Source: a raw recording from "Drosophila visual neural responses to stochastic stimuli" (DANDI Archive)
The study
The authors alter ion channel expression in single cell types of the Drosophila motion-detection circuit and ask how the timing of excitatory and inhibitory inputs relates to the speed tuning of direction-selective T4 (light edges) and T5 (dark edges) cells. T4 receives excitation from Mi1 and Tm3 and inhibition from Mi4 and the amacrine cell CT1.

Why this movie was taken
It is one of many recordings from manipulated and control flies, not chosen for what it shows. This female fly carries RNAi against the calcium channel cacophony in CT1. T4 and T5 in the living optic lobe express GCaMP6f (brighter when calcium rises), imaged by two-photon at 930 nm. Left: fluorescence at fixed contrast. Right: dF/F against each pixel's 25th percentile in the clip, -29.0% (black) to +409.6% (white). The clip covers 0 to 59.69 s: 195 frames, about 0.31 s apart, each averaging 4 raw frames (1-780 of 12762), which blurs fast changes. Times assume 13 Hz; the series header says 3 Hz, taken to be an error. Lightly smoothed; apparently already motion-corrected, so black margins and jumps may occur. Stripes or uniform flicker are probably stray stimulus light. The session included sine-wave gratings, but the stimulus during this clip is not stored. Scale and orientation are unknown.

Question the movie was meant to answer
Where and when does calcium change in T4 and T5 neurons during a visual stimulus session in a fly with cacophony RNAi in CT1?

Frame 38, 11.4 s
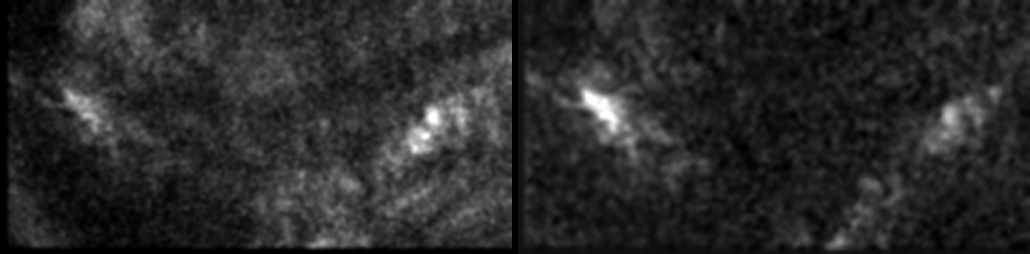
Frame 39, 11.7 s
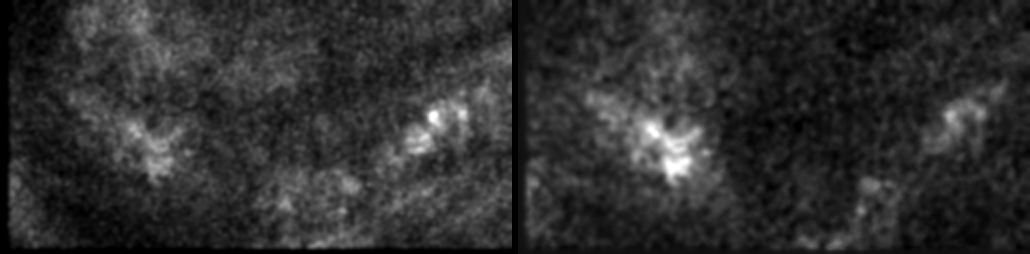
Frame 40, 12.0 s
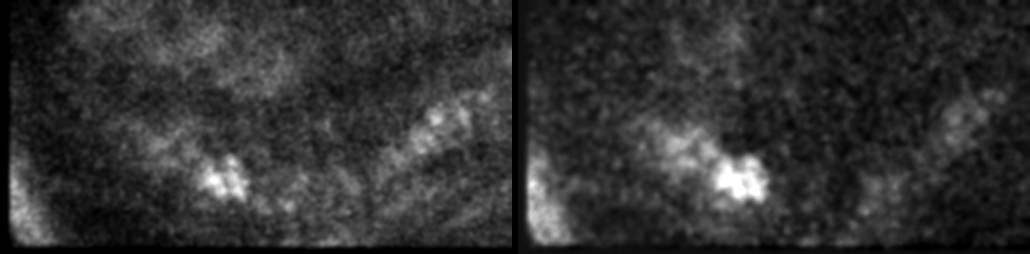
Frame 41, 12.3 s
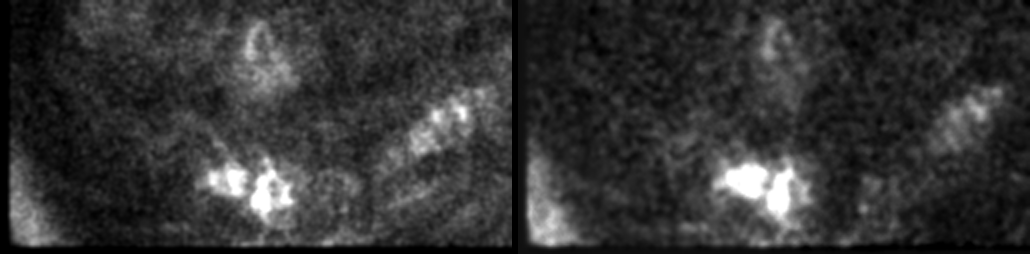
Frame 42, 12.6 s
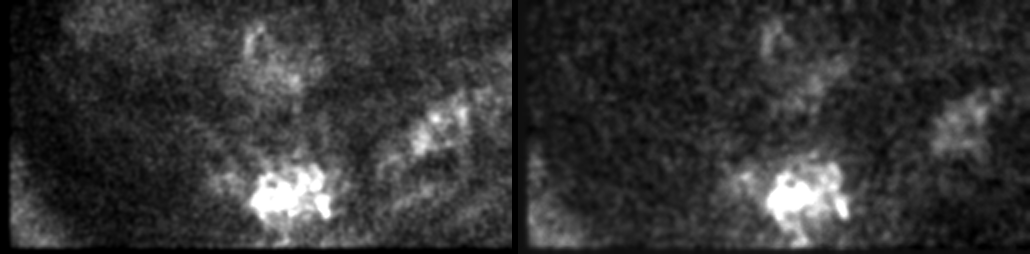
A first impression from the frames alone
Opposite sweep directions use two adjacent lanes of the same strip. Seen: at matched positions along the axis of travel, the two sweeps toward the banded neuropil (12.3 and 24.6 s) light processes on the side of the strip nearer the dark gap. The two sweeps away from it (34.5 and 46.8 s) are strongest in processes on the side nearer the diffuse neuropil. The offset repeats within each direction. Banded terminals return to nearly the same place at 10.2 and 59.7 s, so drift of this size is unlikely. The separation is incomplete: weaker spots or thin neurites in the other lane also appear at 34.5 and 46.8 s. Known: T4 and T5 axon terminals are sorted by direction into lobula plate layers, whereas dendrites of the four subtypes are intermingled. Inference: the strip may hold neighbouring direction layers or axon bundles rather than dendrites, with the weaker lane giving a null-direction response in this CT1-cacophony knockdown. The notes describe the reversal but not the lane change.

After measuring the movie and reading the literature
Opposite motion directions light neighbouring layers
In this fly's visual brain, waves of activity running in opposite directions light two parallel neighbouring strips, which fits the long-known layering of motion-detecting nerve endings by direction.

T4 and T5 neurons come in four kinds, each tuned to one direction, and each kind sends its axon to its own lobula plate layer; neighbouring layers carry opposite directions. The first reader noticed that activity sweeping one way along a strip uses the side nearer a dark gap, and activity sweeping back uses the other.

What cannot be tested comes first. No stimulus log, orientation or anatomy is available, and this excerpt holds two sweeps per direction, in the order toward, toward, away, away. True direction and layer number are therefore inferred, and direction is confounded with time.

Within this fly the lane change is real in 4 of 4 sweeps. Across the strip the toward sweep peaks nearer the gap in all 54 column comparisons between directions, by about 44 pixels, while same-direction pairs show no order. Lanes drawn from the 12 and 34 s sweeps predict the held-out 24 and 47 s sweeps: 189 versus 57% and 64 versus 209%. Drift is under one pixel for blocks and about four for single frames. The raw-fluorescence panel agrees, so baseline and display scaling did not create it; averaging and projection blur along travel but do not shift activity across it.

Repetition is thinner. Of five other movies, the slo control shows the lane order for both sweep pairs (8/11 and 10/11 columns), and the Mi1 control only for the dark-type pair (11/12; light-type 7/14). One knockdown fly has a repeatable direction index without reliable lane order, another has no dark-type signal, and the CT1 control does not reproduce it (r -0.12, weak signal). So the split can occur without the knockdown, in two control flies; how general it is was not shown.

A rim at lower left responds at 12 and 34 s and hardly at 24 and 47 s, so I infer alternating light and dark edges. Such a polarity pattern also repeats within the strip (r 0.38 against 0.84 for direction): the lanes are not a pure direction map.

The best explanation is two neighbouring lobula plate layers, probably 1 and 2, swept retinotopically. That half of the reader's inference is supported but not proved. The other half, a knockdown-induced null response in the weaker lane, is not: held-out leak is 0.27-0.38 here, 0.38-0.43 in slo and 0.28-0.62 in Mi1. Neurites crossing the near-gap lane suggest passing axons, untested.

The source paper could not be opened. The layering itself is established; the nearest opened paper, PMC5047565, maps it with two-photon imaging. Nothing biological is left as new.

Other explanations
(1) Motion or focus artefact, <2%: blocks at most 0.9 px, frames at most about 4 px against about 44 px; a focus shift was not measured separately, but banded tissue stays in register. (2) Recording time rather than direction, about 3%: confounded in this clip. The other flies had the same apparent sequence, so they do not break it; travel reversal between 24 and 34 s and the absence of a lane change within each pair speak against. Later repeats of the session, not available, would settle it. (3) Contrast polarity instead of direction, about 2% as the sole cause: same-polarity maps correlate 0.07 and -0.03 in the strip. As an added component it is real: index r 0.38, null 0.18. (4) Sorted dendrites of T4/T5 subtypes, about 5%: subtype dendrites are intermingled in one layer (established knowledge); no anatomy here to exclude it. (5) CT1-knockdown null leak as the cause of the weaker lane, about 3%: control leak is mostly equal or larger, but one clean knockdown fly against two controls, planes unmatched.

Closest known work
Nearest opened: PMC5047565 (passages opened), two-photon imaging of T4/T5 terminals, cardinal directions in specific lobula plate sublayers. Same arrangement; differs by gratings, GCaMP5 and a focus on diagonal motion. Left as new: nothing beyond seeing it as travelling sweeps in one CacRNAi fly. PMC7069908 (passages opened), review describing Maisak et al. 2013: one direction per layer, adjacent layers opposite; T4 for light and T5 for dark edges. PMC5997761 (passages opened): layers 1-4 are front-to-back, back-to-front, up, down. PMC13211874 (passages opened): T4/T5 pixels assigned to layers A-D; blocking C2/C3 raises null responses; different manipulation. PMC8371135 (passages opened): CT1 contrast responses, not lanes. PMC3830704 (Maisak 2013): could not be opened.

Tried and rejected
Whole-panel maps mixed in the polarity-driven rim (12/34 r=0.40; in slo, polarity index 0.52 beat direction 0.44), so tests were redone inside the strip for every movie, where direction leads polarity in slo (0.75 vs 0.36) and Mi1 (0.60 vs 0.13). The strip boxes for other movies were hand-set after seeing maps. The CT1 control's whole-panel r=0.27 fell to -0.12 in its box: negative. Weighted centroids in controls failed for 12 vs 34 s (14 sd 26; 6 sd 18 px) and were as large between the two away sweeps (23 and 28 px); reported as evidence against a clean repeat. In the slo control two of four centroid tracks (12 and 24 s) do not run steadily in one direction (slopes +6 and -11 px/frame). Tests not possible: layer identity, true direction, later repeats. PROCESSING: averaging 4 raw frames blurs along the travel axis and the event maximum merges frames; neither moves activity 44 px across the strip, and raw fluorescence agrees. Excerpting 60 s does limit the case to two sweeps per direction and creates the time confound.

